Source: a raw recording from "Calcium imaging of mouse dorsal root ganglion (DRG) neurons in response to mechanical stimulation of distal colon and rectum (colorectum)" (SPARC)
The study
The authors remove mouse colorectum, spinal nerves and attached T12 to S1 DRGs, keep them in 32–34°C Krebs solution, and apply mechanical and chemical stimuli to the colorectum to characterize its sensory neurons and locate them among the ganglia.

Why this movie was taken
It is one of many recordings made to catalogue neuronal responses, not chosen for what it shows. It films the L6 DRG of mouse 20200930 (saline group) during graded colorectal distension (steps from 15 to 60 mmHg, stimulus read from the file name). VGLUT2 sensory neurons express GCaMP6f (brighter when calcium rises); only a small share of a ganglion's neurons serve the colon. Left: widefield fluorescence, reduced in size. Right: the same field aligned, each spot's rise over baseline relative to its surroundings (black none, white 7%), lightly smoothed in space and time; it hides field-wide changes, and focus shifts, movement or debris can light it up. Rings or crescents there during tissue shifts are probably dust on the optics. 175 frames, one in 7 of 1225, so brief events may be missed. No time stamps (complete recordings in this series last about 30 to 35 s); stimulus onsets and scale not recorded.

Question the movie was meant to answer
Do any neurons in this ganglion change calcium during colorectal distension, and if so which, when and for how long?

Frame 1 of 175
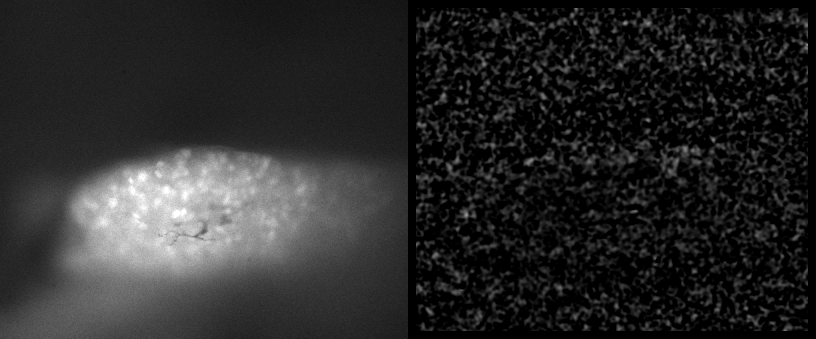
The L6 ganglion holds the cell bodies of sensory neurons whose axons run out to pelvic organs, skin and muscle and centrally into the spinal cord. Here, dozens of VGLUT2 (glutamatergic) neurons show as bright round somata packed beneath the ganglion's convex edge, blurring where tissue curves out of focus. In other work, stretching the colorectal wall opens mechanically gated channels in afferent endings, and the resulting spikes travel along the pelvic nerve. When spikes invade the soma, voltage-gated calcium channels open, and GCaMP6f brightens within a fraction of a second, then fades over a second or so as calcium is cleared. Stepping pressure from 15 to 60 mmHg should therefore reveal which few somata serve the colon, and whether they have low or high thresholds, adapt quickly or fire throughout.

At this moment no neuron is convincingly active. The rise-over-baseline map shows only fine speckle, as strong over empty bath as over the ganglion, and the slightly brighter patch near the ganglion's left end is too weak to call a response. The bright somata probably differ in GCaMP expression, resting calcium or depth, so brightness alone does not mark firing. The colorectum is probably not yet distended, though onset was not recorded.

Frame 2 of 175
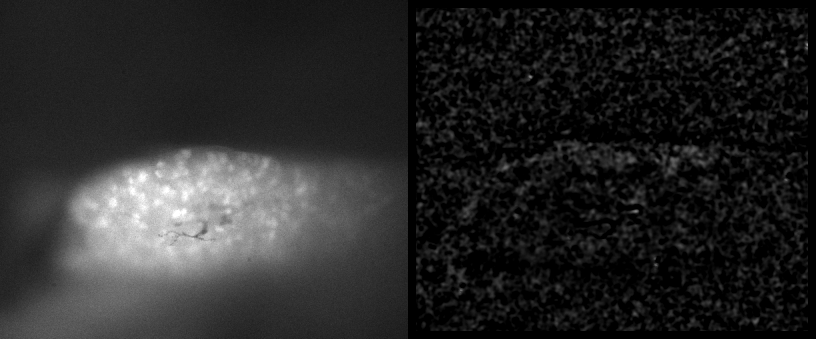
The L6 neurons still appear to be at rest. No soma-sized spot rises out of the map, and the round cell bodies keep the same relative brightness as before. A faint, continuous band now stands out along the ganglion's convex edge, spanning many neighbouring somata. Colonic afferents are a sparse minority scattered among neurons serving other tissues, so distension should light up separate, cell-shaped spots rather than a whole margin. The ganglion has not moved between these two samples and the band was already faintly there, so it is neither a new shift nor a new calcium rise. The map scores each spot against its baseline, so a steady band may only mean that the tissue edge lies slightly differently here than during most of the recording. A weak calcium rise shared by many edge neurons cannot be ruled out, but it would be unusual for a gut stimulus.

This interval therefore gives no evidence that distension-evoked spikes have reached these somata. Any single-neuron response will have to stand out from this band and keep a soma's outline over successive frames.

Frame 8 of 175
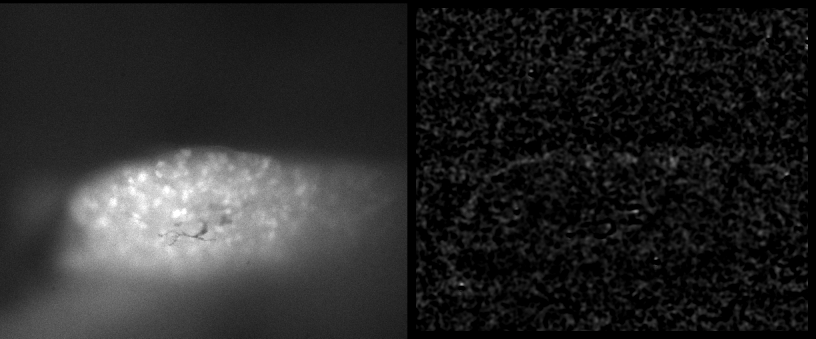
The ganglion is pulled toward its convex side, and no L6 neuron visibly responds. The shift begins between frames 6 and 7 and by frame 8 reaches about a third of a soma's width, while no soma brightens and holds its outline. Dust on the optics, which does not travel with the tissue, is left offset and appears as point-like spots over the empty bath and small crescents near the debris. The band along the convex margin thins as the tissue moves, which fits an edge effect of position. Calcium clearing from many margin neurons would more likely have left a fading, cell-textured patch.

The ganglion is still tethered to the colorectum by its nerve, so a first pressure step stretching the gut wall could have tugged on it. That is a guess from one shift; drift or bath flow could look similar. If distension has begun, it has not yet recruited any neuron detectable here, though responses briefer than the sampling could be missed.

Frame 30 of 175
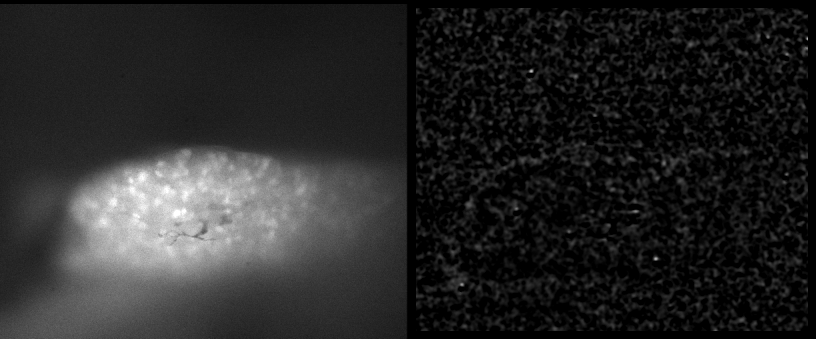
The L6 neurons stay at rest while the ganglion is held in its shifted position. If the recording lasts 30 to 35 s like others in the series, this stretch covers roughly 4 s, and the displacement barely changes throughout. Such a steady hold fits a sustained pull through the nerve better than wavering bath flow, so the colorectum may already be at its first pressure step. Sustained firing by a tonic, low-threshold colonic afferent should then have built a visible GCaMP6f signal, since in this kind of preparation single spikes usually raise soma fluorescence by more than 3% (PMC6513768). No soma shows such a rise. If the gut is distended, colonic neurons in view are either below threshold or too deep or blurred to register.

The closest candidate is a weak patch at the shoulder of the convex margin, where the in-focus somata give way to blurred tissue. It flickers and breaks into different fragments without rising steadily or settling into one cell's shape, so residual edge movement explains it better than calcium entry. The tiny bright points, some over empty bath, stay in place and are too small to be somata.

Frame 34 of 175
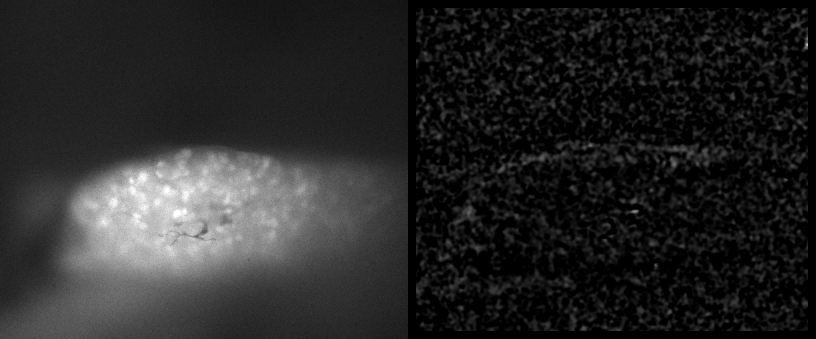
The ganglion springs back to its original position at frame 32, and its neurons stay at rest. Over the rest of this 0.7 s, if the recording has the usual length, the convex margin brightens into a nearly continuous line, strongest at the shoulder where sharp somata give way to blurred tissue. Firing colonic neurons should appear as separate round cells. This signal instead follows the tissue border across many neighbours and resembles the band present before the shift, while the dust spots over the bath fade because the tissue is no longer offset from them.

The shift lasted from frame 7 to 31, about 25 samples or 4.3 to 5 s. A published protocol for this preparation holds each pressure step for 5 s (PMC6513768), so the hold was probably the first distension step and the return its release, although no pressure trace confirms this. No soma is left brighter after the release, as one clearing calcium over a second or so should be. A weak response in an edge neuron could be hidden within the band.

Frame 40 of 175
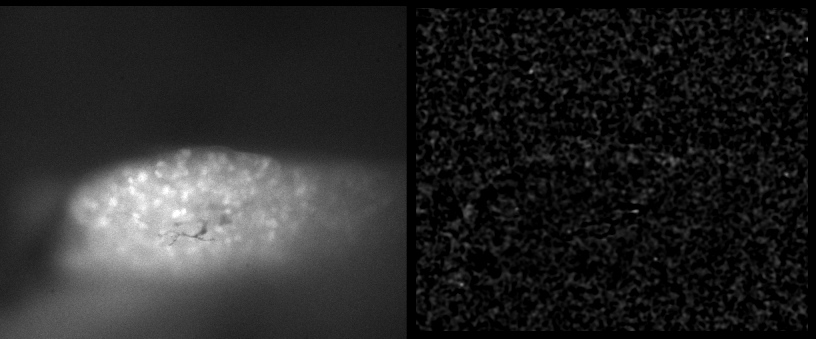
The ganglion rests in its original position until frame 39 and is then pulled again at frame 40, further than before, to about half a soma's width. No L6 neuron responds at once. The band along the convex margin persists and spreads around the blunt end while the tissue is at rest, then drops sharply in the last sample as the tissue moves. GCaMP6f normally takes longer to dim as neurons clear calcium, and independent somata would not fade in unison, so position explains the band. Point-like spots reappear over the empty bath at the same moment, as fixed dust should beside offset tissue.

A faint patch beneath the shoulder outlasts the band, but it neither grows nor rounds into a soma. The two pulls are 33 samples apart, and the second is about 1.5 times larger. That is what a graded series of pressure steps transmitted through the nerve would produce, so the second distension step has probably just begun. Drift would not be expected to repeat in the same direction so abruptly.

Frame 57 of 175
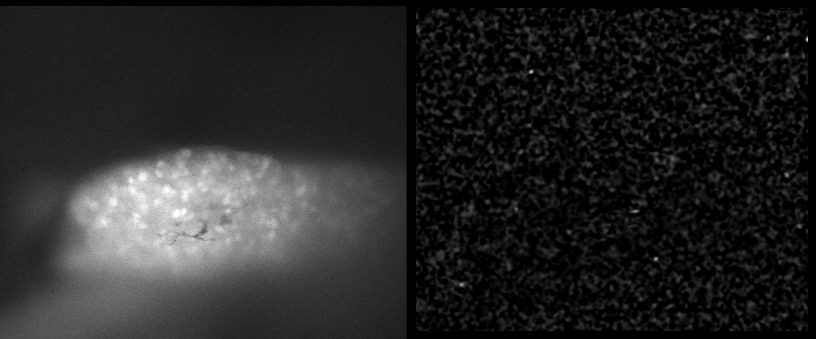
The L6 neurons stay at rest while the ganglion is held at its second, larger displacement for another 3 s or so, assuming the usual recording length. The hold is nearly constant, as a sustained pressure step would make it, yet no soma shows a rise that outlasts the flicker. The faint patch beneath the shoulder weakens, reappears, is almost gone a few samples later and then returns, without brightening overall or rounding into one cell. A colonic afferent firing through a pressure step should instead hold or build its GCaMP6f signal, so edge tissue remains the likelier cause. A neuron firing a few scattered spikes could also flicker weakly, and this movie cannot exclude that.

A thin line briefly follows the convex margin toward the blunt end and is gone by the next sample, again acting as a shared edge rather than as separate cells. If this is the second step, probably 30 mmHg in the published order (PMC6513768), it is already in the noxious range, and it has recruited no detectable neuron in this view.

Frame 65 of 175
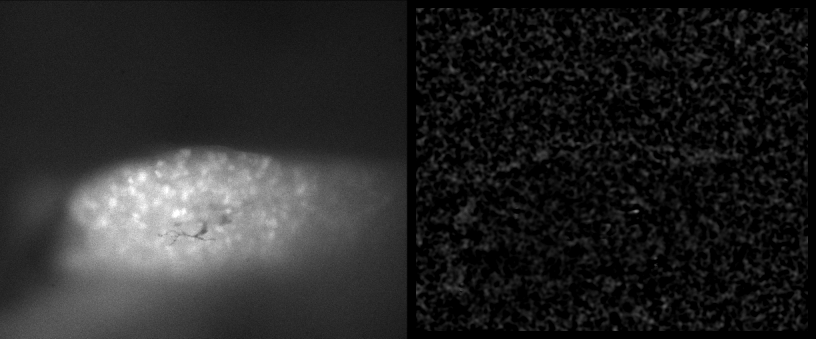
The L6 neurons remain at rest as the second pull ends. The ganglion stays displaced until frame 64 and returns to its original position within a single sample at frame 65. Over the 1.5 s before this, if the recording has the usual length, the patch beneath the shoulder holds weakly, then sinks into background flicker without becoming a round soma. That weakens the case for a colonic neuron firing through this probable pressure step, although a few scattered spikes could still be missed.

With the return, the convex margin reappears as a faint, broken band, with a diffuse patch near the blunt end, just as the dust spots over the bath fade. The same exchange accompanied the first return, so the band marks the resting position rather than many edge neurons taking up calcium together. The second hold lasted 25 samples, like the first, which strengthens the reading that the colorectum is being distended in timed steps. The short streak beside the surface debris persists throughout but is too thin to be a soma.

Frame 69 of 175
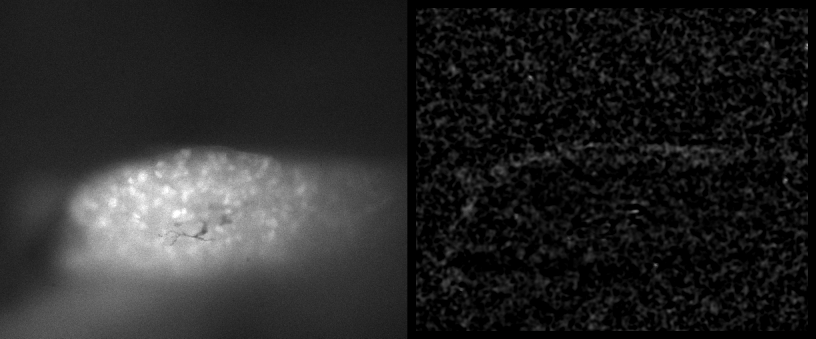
The ganglion rests in its original position, probably between pressure steps, and its L6 neurons stay quiet. Over about 0.7 s, if the recording has the usual length, the convex margin goes from faint fragments to a nearly continuous line, from the blunt end past the shoulder. The tissue has hardly moved meanwhile, so this gain is mostly the map's time smoothing catching up with the return at frame 65. Calcium entry would fill separate round somata, whereas this band restores the border pattern seen whenever the ganglion is not being pulled.

A diffuse patch near the blunt end persists but lies along the edge and never rounds into one cell, so it is not a convincing colonic neuron. Just after a release, a neuron that had fired through the step should still be clearing calcium, and no soma shows such a decaying signal. A weak edge-neuron response could still be masked by the band.

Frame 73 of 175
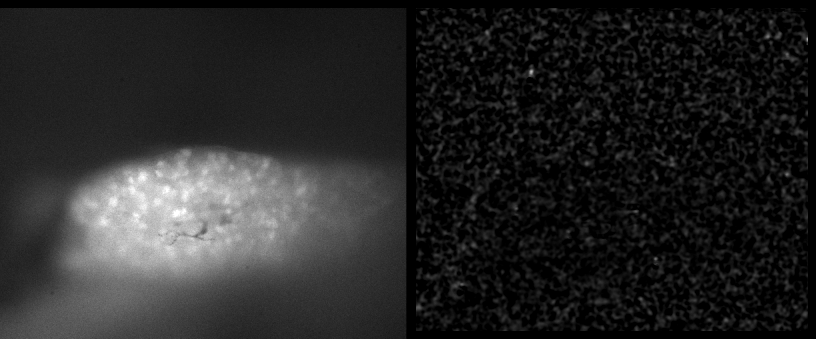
The ganglion is pulled a third time, at frame 73, and its L6 neurons show no convincing distension response. The convex margin stays bright while the tissue rests, then is essentially gone as the ganglion jumps by roughly two thirds of a soma's width, further than in the two earlier pulls. The dark specks in the bath are left offset from the aligned ganglion, a direct sign that the tissue itself moved. This supports movement over calcium clearing from dozens of edge neurons at once.

With the band gone, no bright soma is left behind. Two weak spots just inside the margin barely exceed the flicker and would have to persist to suggest a colonic neuron. The three pulls began at frames 7, 40 and 73, exactly 33 samples apart, and each was larger than the last. Bath flow, handling or drift would not keep such time, so the pulls very probably mark pressure steps reaching the ganglion through its nerve, the third now starting. Another L6 focal layer and the L5 ganglion of this animal shift at nearly the same samples, as a programmed stimulus would require.

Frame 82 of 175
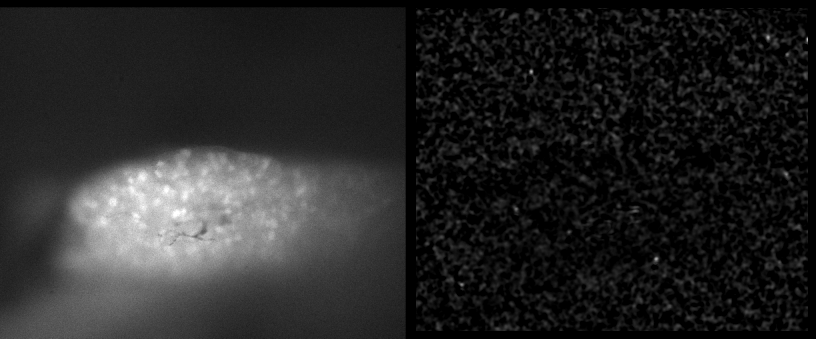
The L6 neurons remain at rest while the ganglion is held in its third displacement. Over about 1.7 s, if the recording has the usual length, the convex margin does not re-form, and the two weak spots just inside it sink into the flicker, so neither was a colonic neuron filling with calcium. A tonic afferent driven by this probable step, 45 mmHg in the published order (PMC6513768), should have built a lasting, soma-sized GCaMP6f rise, and none appears.

What persists is point-like: spots over the bath, near the blunt end and along the ganglion's lower border hold their places but are smaller than somata. They fit dust left offset from tissue that stays displaced. The streaks beside the debris also return, again without a cell's shape. The near-constant offset, creeping only slightly further, fits nerve and gut wall held under tension. The step has recruited no detectable neuron so far, though deep, out-of-focus or briefly firing cells could be missed.

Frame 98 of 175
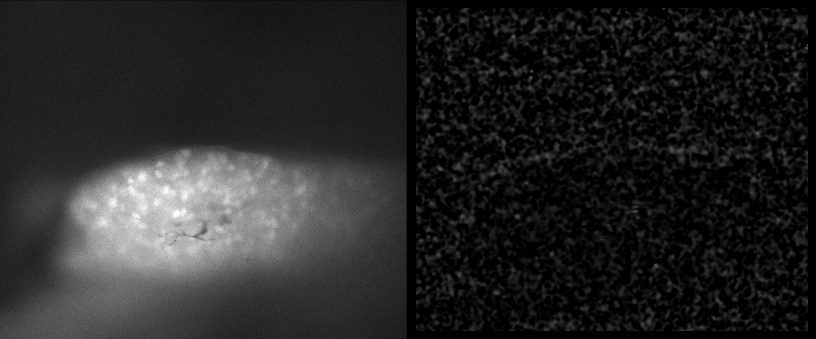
The L6 neurons stay at rest through the remainder of the third pull, roughly another 3 s if the recording has the usual length, and the ganglion then returns. Until frame 96 the convex margin stays dark and the bath spots keep their places, as dust would beside tissue that is offset but still. At frames 97 and 98 those spots fade and a faint, broken band returns along the margin and the blurred tissue beyond the shoulder. That band spans many cells and never forms a round soma, so it marks the resting position again rather than calcium entry.

The hold lasted about 24 samples, or 4 to 5 s, and ended abruptly, like the two before it. Three holds of equal length and growing size fit colorectal tension rising and releasing through the nerve in timed steps. No neuron detectably raised its calcium during the hold, and none is left clearing calcium after it. A high-threshold afferent responding at this pressure is therefore absent from the sharply focused cells, or its rise was below about 3%.

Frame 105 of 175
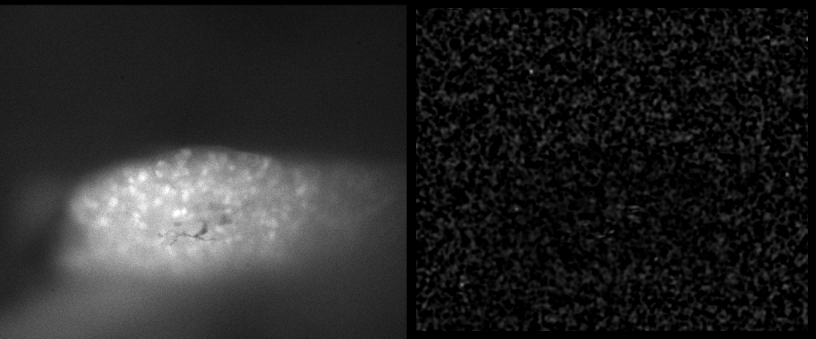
The ganglion rests for about a second between pulls, then starts to move again, while its L6 neurons stay at rest. From frame 99 to 104 it sits in its original position, and a broken band lingers along the convex margin, strongest in the blurred tissue beyond the shoulder. Its brightest fragments change shape and place between samples, so no single soma is holding a calcium rise. Late on, a faint patch also appears along the lower border, again following an edge.

In the last sample both bands nearly vanish as the ganglion is caught partway through another pull. Independent neurons would not clear calcium so abruptly and together. The pause since the third release lasted about seven samples, much like the earlier pauses, so the tissue is not wavering at random. A fourth distension step is probably beginning at frame 105, and no neuron detectably responds yet.

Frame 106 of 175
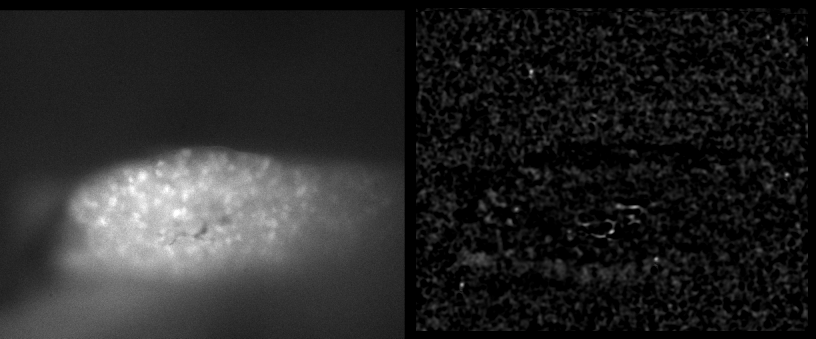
The ganglion is pulled to its largest displacement so far, about one soma's width, and no L6 neuron shows a convincing calcium response. This completes the fourth pull begun one sample earlier, again on the 33-sample rhythm, and fits the strongest pressure step. The surface debris loses its crisp fine branches and gains bright outlines, so the tissue probably also tilted or moved in depth. A diffuse band brightens along the lower border while the convex margin falls below its surroundings. Firing colonic neurons would not produce such paired gain and loss at opposite edges.

Several small, irregular patches appear together among the somata near the blunt end. They are the first cluster inside the cell field, but they arise in the same sample and proportion as the debris outlines, so refocused somata explain them better than spikes. Only patches that follow their own time course would suggest colonic neurons. The likely cause is the colorectum pulling on its nerve at high pressure, while any neuronal response to that pressure remains to be seen.

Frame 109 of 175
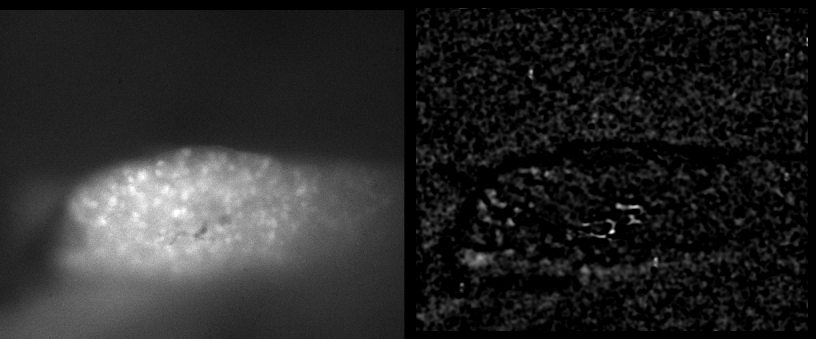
The ganglion stays at its largest displacement, and no L6 neuron yet shows a separable distension response. Over about 0.5 s, if the recording has the usual length, the patches among the blunt-end somata strengthen and hold their places. An arc just inside the convex margin and a diffuse patch at the lower corner do the same. They build together with a dark rim outside the ganglion and with the debris outlines, while the debris itself looks softer. Debris holds no calcium indicator, so a change of depth or tilt that refocuses many somata remains the likeliest cause.

The ganglion as a whole brightened by about 1% with this pull while the bath dimmed slightly, as it did with the second and third pulls. That shared step vanished within a sample or two at each earlier release, faster than calcium is cleared, so it probably comes from tissue moving relative to light and focus. Two or three blunt-end patches approach soma size and are the best candidates so far. Outlasting the displacement, or fading independently of it, would favour firing.

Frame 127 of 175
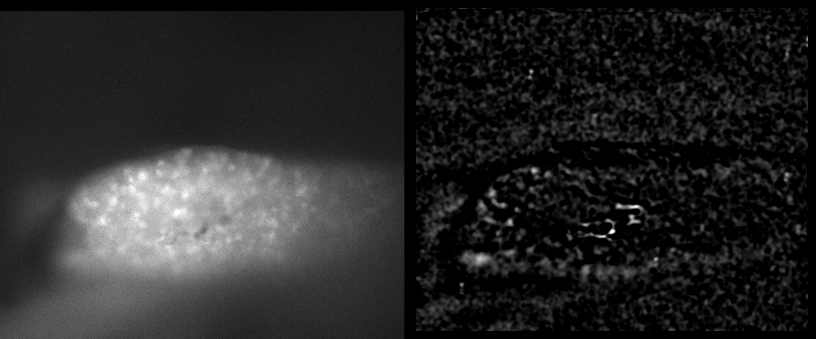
The L6 ganglion is held at its largest displacement, and still no neuron separates itself as a distension response. Over about 3 s, if the recording has the usual length, the ganglion creeps slightly further, as tissue held under tension may. The blunt-end patches, the arc inside the convex margin, the lower-corner patch and the debris outlines all strengthen gradually along with it, by roughly a quarter. Firing afferents would be expected to adapt, fluctuate or fade at different rates. Inert debris following the same course as the somata instead ties their signal to position and focus.

The somata also change in both directions. Those near the blunt end gain slightly, while more of those toward the middle and the shoulder lose, as a tilted ganglion would produce and a pressure-evoked calcium rise would not. Several blunt-end patches look like hooks or crescents rather than filled somata, which fits cell borders shifted or refocused. Tonic firing in one or two blunt-end neurons could still hide beneath this pattern.

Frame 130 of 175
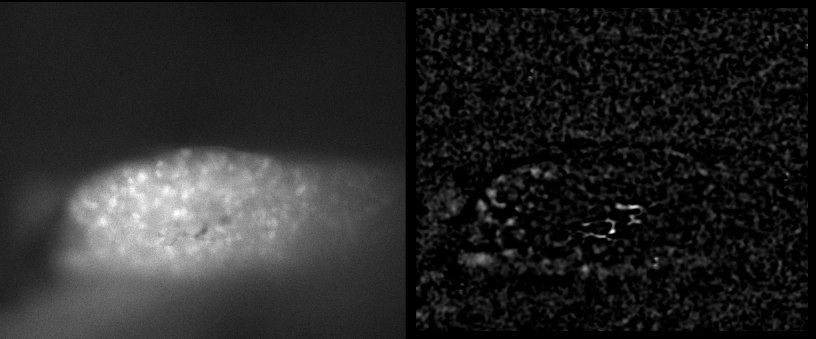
The ganglion springs back as the fourth pull ends, and the signals among its L6 neurons drop with it. It stays displaced through frame 129, then covers most of the return within one sample at frame 130. The dark rim outside the ganglion thins, and the lower-corner patch, the blunt-end patches, the arc and the debris outlines all weaken in that same sample. In the fluorescence itself the soma pattern falls by nearly half and the debris pattern by a third within about 0.2 s. Calcium in DRG somata usually takes 1 to 2 s to clear (PMC6513768), so most of this loss is movement.

The blunt-end patches keep their places, including the hook and two spots in the arc, and seem to fade less than the rim, though smoothing over time also delays their loss in the map. A slowly clearing remainder is still possible. The hold lasted about 24 samples, like the others, so its end was very probably the release of the last, strongest distension step.

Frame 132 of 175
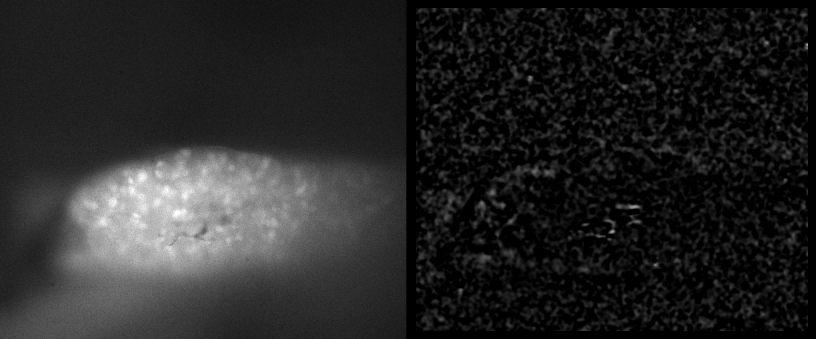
The L6 neurons lose most of their apparent signal as the ganglion completes its return, so the frame 109 test leans clearly against firing. Within about 0.4 s, if the recording has the usual length, the blunt-end patches, the hook, the two spots in the arc, the lower-corner patch and the dark rim have faded together, to roughly a third of their held strength. The outlines around the surface debris dim to the same fraction while its fine branches sharpen. Debris contains no calcium indicator, so its matching decline points to movement and refocusing as the shared cause.

In DRG somata GCaMP6f usually returns to baseline over 1 to 2 s (PMC6513768), slower than this loss, and no soma fades on its own schedule. The remnants of the arc and hook barely exceed the flicker, and a trace of rim persists beside them, which suggests incomplete recovery of position rather than lingering activity in colonic neurons. A small calcium component cannot be excluded.

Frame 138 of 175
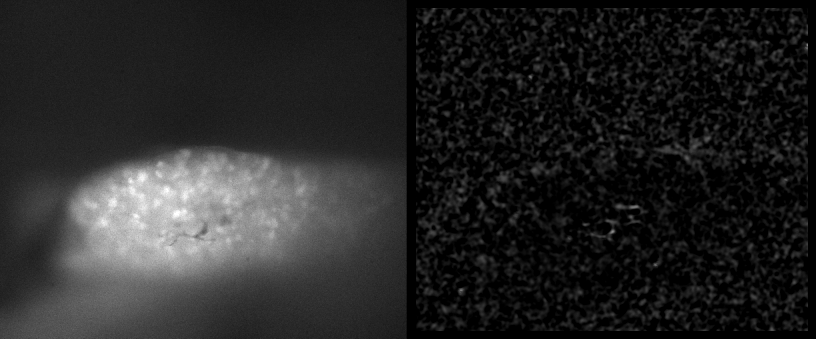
The L6 neurons lose the last of their apparent signal, and no soma stays clearly raised after the fourth pull. Over about 1.1 s, if the recording has the usual length, the hook near the blunt end and the spots in the arc fade gradually until they barely differ from the flicker. The dark rim outside the ganglion fills in over the same samples, so the tissue probably finished settling as they faded.

The debris outlines weaken by about as much over these samples, leaving a faint remnant like that of the arc. Somata and inert debris therefore keep the same course to the end, and the slow tail needs no calcium clearance to explain it. A small calcium component in one or two cells cannot be excluded, but no cell separates from its neighbours.

A faint forked streak grows at the shoulder, following the tissue border as in earlier edge episodes. It probably reflects a slightly different resting position or focus after the strongest pull rather than a newly recruited colonic afferent.

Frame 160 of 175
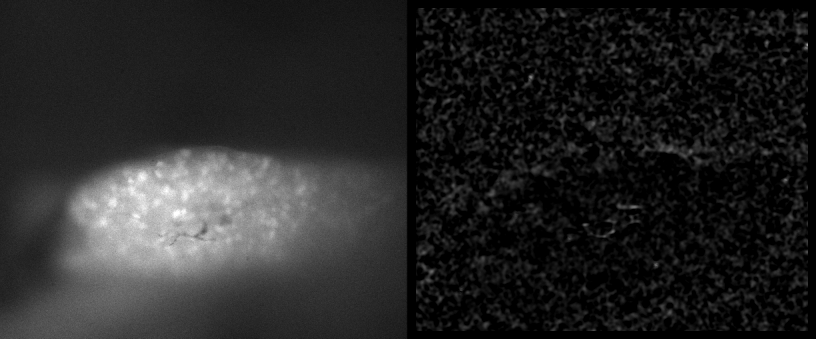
The L6 neurons stay at rest after the fourth pull. Over about 4 s, if the recording has the usual length, no soma brightens and keeps its outline, and the blunt-end patches, the hook and the arc spots do not return. The ganglion is not pulled again, so the colorectum has probably been emptied back to low pressure, and there is no sign of delayed firing or after-discharge in any focused cell.

The forked streak at the shoulder did not keep growing as it seemed to at frame 138. It loosens into a faint, diffuse band, then sharpens in the last sample into a thin line along the tissue border, with a darker strip just beneath. Gain beside loss along an edge fits a small shift or refocus better than calcium filling a round cell. The debris streaks barely change, and the ganglion rests about a tenth of a soma's width to the side of its starting position, so it did not recover fully from the strongest pull.

